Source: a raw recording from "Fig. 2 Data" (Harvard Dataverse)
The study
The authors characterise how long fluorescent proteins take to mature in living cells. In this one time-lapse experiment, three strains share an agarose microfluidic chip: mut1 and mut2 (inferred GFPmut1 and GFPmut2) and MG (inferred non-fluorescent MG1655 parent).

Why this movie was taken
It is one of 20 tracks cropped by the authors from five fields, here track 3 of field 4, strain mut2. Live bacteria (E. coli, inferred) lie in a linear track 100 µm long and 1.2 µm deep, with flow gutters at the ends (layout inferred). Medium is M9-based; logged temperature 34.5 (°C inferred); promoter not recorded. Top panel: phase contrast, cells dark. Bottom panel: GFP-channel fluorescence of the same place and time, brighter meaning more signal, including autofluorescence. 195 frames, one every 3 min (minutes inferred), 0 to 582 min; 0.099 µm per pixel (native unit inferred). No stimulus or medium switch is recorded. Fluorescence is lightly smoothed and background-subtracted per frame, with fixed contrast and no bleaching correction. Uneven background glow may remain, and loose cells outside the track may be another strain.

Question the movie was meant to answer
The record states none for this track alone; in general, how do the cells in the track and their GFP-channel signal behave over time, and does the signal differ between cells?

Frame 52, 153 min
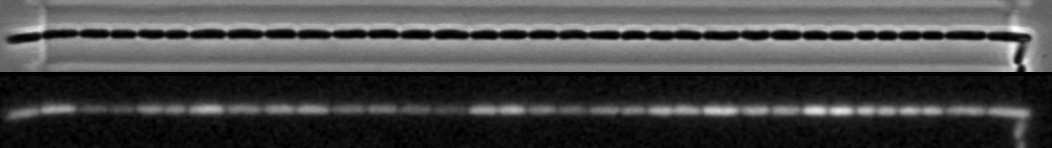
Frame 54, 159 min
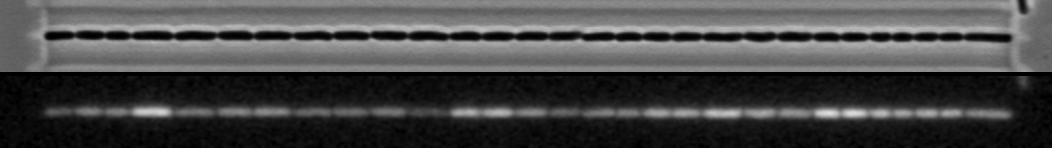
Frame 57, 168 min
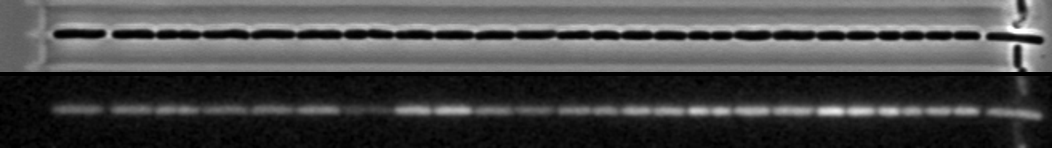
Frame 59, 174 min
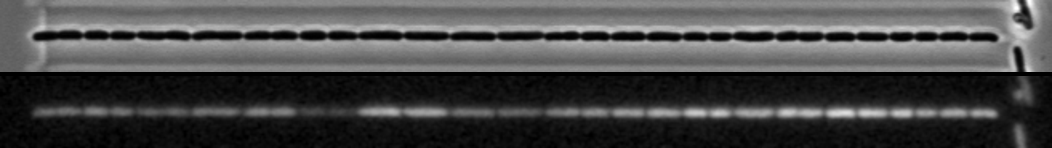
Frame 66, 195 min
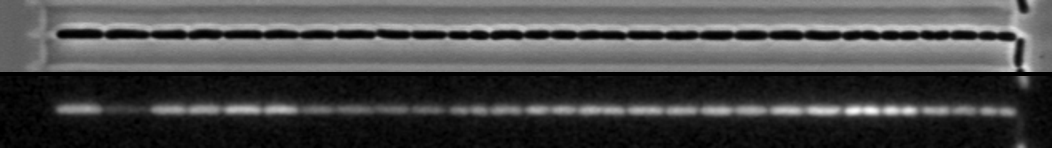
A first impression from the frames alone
A local group of cells grows slowly and becomes short for several generations, then recovers without a recorded medium change. From about 140 to 290 min the cells nearest the near mouth are visibly shorter than the rest. The notes measure doubling times of about 55-95 min there, against 30-40 min elsewhere in the same line, and about 36 min there by 315 min. A slowdown confined to one end, in cells close to the gutter supply, is not what simple nutrient depletion in mid-track would predict. Candidates (inference) are a heritable physiological state in one lineage, local flow or feeding disturbance, or mechanical load. The recovery argues against permanent damage or mutation.

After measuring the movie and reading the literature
One bacterial family grew slowly beside fast kin
In a line of dividing bacteria, one family grew about half as fast as the relatives touching it and made shorter cells for two to three generations, and the spot it held returned to normal mainly because fast relatives pushed the slow cells out.

One test is missing and should be named first: I did not measure, across tracks, whether cells near the right-hand mouth slowed together at 145-290 min. By eye, another track of the same field and the no-GFP track show milder slowing toward that end at overlapping times. A shared trigger is therefore open.

The short, slow cells are real. I segmented the line in phase contrast and followed almost every cell through division. From about 145 to 290 min, cells at x 830-930 px grew mostly at 0.45-0.8 per h, against about 1.25 for the movie, and the slowest were born near 2 um instead of 3 um.

Once slow, cells stayed slow by family. Of 14 strictly selected slow cells, 11 belong to one family, whose branches trace to one cell at frame 6. Two branches stayed near the right-hand mouth. A third, missed by the first reader, moved left by more than 400 px at about 0.4 per h, slower than its neighbours in 42 of 42 and 45 of 45 frame comparisons. At the right-hand group, growth changed across one cell contact, 1.34 against 0.55 per h, in 56 of 56 comparisons of that single boundary. At x 800-860, fast and slow relatives grew at different rates in the same place; further right there were no fast cells to compare.

Some results go the other way. The founding clone slowed gradually and in one place, and distant cells dipped mildly too. Touching pairs of unknown kinship correlated in two movies, and memory was weak in tracks without a slow family.

The 'recovery' was mainly replacement: fast relatives had pushed the family out by about 350 min. Three last-generation slow cells sped up and three did not, so reversal is only suggested.

One of five other movies repeats it at similar size: 10 of 16 slow cells in FOV001-006 share one ancestor, in another place and at another time. FOV004-006 has a small family of three. The remaining three tracks have none, including the one no-GFP track, where tracking was poorer.

Old-pole ageing is far too small, and GFP brightness does not predict growth in the GFP movies tested. Cause and mechanism are untested.

The nearest paper I opened reports slow E. coli sub-lineages under streptomycin; inherited growth without stress is also known. What remains is a cell-by-cell case without recorded stress. The source paper could not be read; the record is silent.

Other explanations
1. Local feed, flow or load as sole and continuing cause: about 7%. Against: sharp one-cell boundary, both rates at the same x, a slow branch leaving. Gutter cells at that mouth are also still present after recovery.
2. Local or chip-wide disturbance as trigger, then carried by descent: about 30%, included within the main reading. For: onset near one place, mild slowing elsewhere at overlapping times, the FOV004-006 family. Against: unrelated cells just left and right of the clone grew at 1.2-1.46 per h at onset; the FOV001-006 family began in the left part at about 350 min.
3. Tracking or segmentation artefact: about 2%. Residuals are low and the short cells are seen by eye.
4. Old-pole ageing as full cause: about 5%. Old-pole sisters were slower by 0.015-0.045 per h in five tracks, against a deficit of 0.5-0.9.
5. GFP burden: unresolved, about 10%. Growth does not track GFP in three GFP movies (rho -0.03, 0.06, 0.06), although the 9 slowest main-movie cells were somewhat brighter (66 v 48 counts); in MG the dim signal did correlate with growth (rho -0.44), unexplained. Only one no-GFP track was opened.
6. Mutation: about 5%. The sister branch escaped and 3 slow cells sped up, but most of the family left before reversal could be seen.
7. Aggregates, a stringent-type response, plasmid state or a regulon switch are possible mechanisms, none tested.

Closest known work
Nearest: PMC3527273 (Ni 2012; passages opened): slow sub-lineages beside fast ones in E. coli microcolonies, memory up to three generations under streptomycin, about one generation half-life of autocorrelation without. Same: a slow sub-lineage, similar duration. Differs: antibiotic stress and a heat-shock reporter; here no stress is recorded.
PMC7932692 (Vashistha 2021; passages opened): sister E. coli cells share growth rate for several generations, and traps differ as micro-niches. Same: inherited growth, and a warning about local environment. Differs: population-level memory of sisters; the passages read show no half-speed clade beside fast kin.
PMC546039 (Stewart 2005; passages opened): old-pole cells about 2.2% slower. Same: inherited slowing. Differs: far smaller.
PMC6112618 and PMC4557116: abstracts only; stress-induced inherited aggregates, and stress signatures in slow cells.
Left as new: two sizeable slow families without recorded stress, mapped cell by cell against touching fast kin.

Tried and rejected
Place as continuing cause. Squeezing of the right-hand cells (width unchanged). GFP level as predictor in GFP movies. Old-pole ageing as sufficient cause.
Withdrawn: my earlier statement that FOV004-006 shows no shared slowdown at the mouth. Its near-mouth cells were not measured numerically, line-end cells are excluded by the method, and its slow family overlaps in time.
Also against the simple picture: in FOV004-006 the only adjacent sister of a slow cell grew at 1.06 per h (n=1); kinship bins beyond three generations are small and erratic (5 generations: -0.57, n=9).
Data handling: the movies are crops of a single plane, enlarged 1.6x, with fluorescence smoothed and background-subtracted per frame. No projection or time-averaging of the raw frames is recorded. Lengths come from phase contrast, so smoothing the fluorescence cannot shorten them, and enlargement applies to all cells equally. My growth maps average 18 min windows and drop line-end cells. The matcher assumes about 1.2 per h, which would hide slow growth rather than create it. Bands where tracking broke in MG, FOV001-006 and FOV004-006 gave no growth windows. GFP output (32 and 19 v 84 counts per h) ignores bleaching.

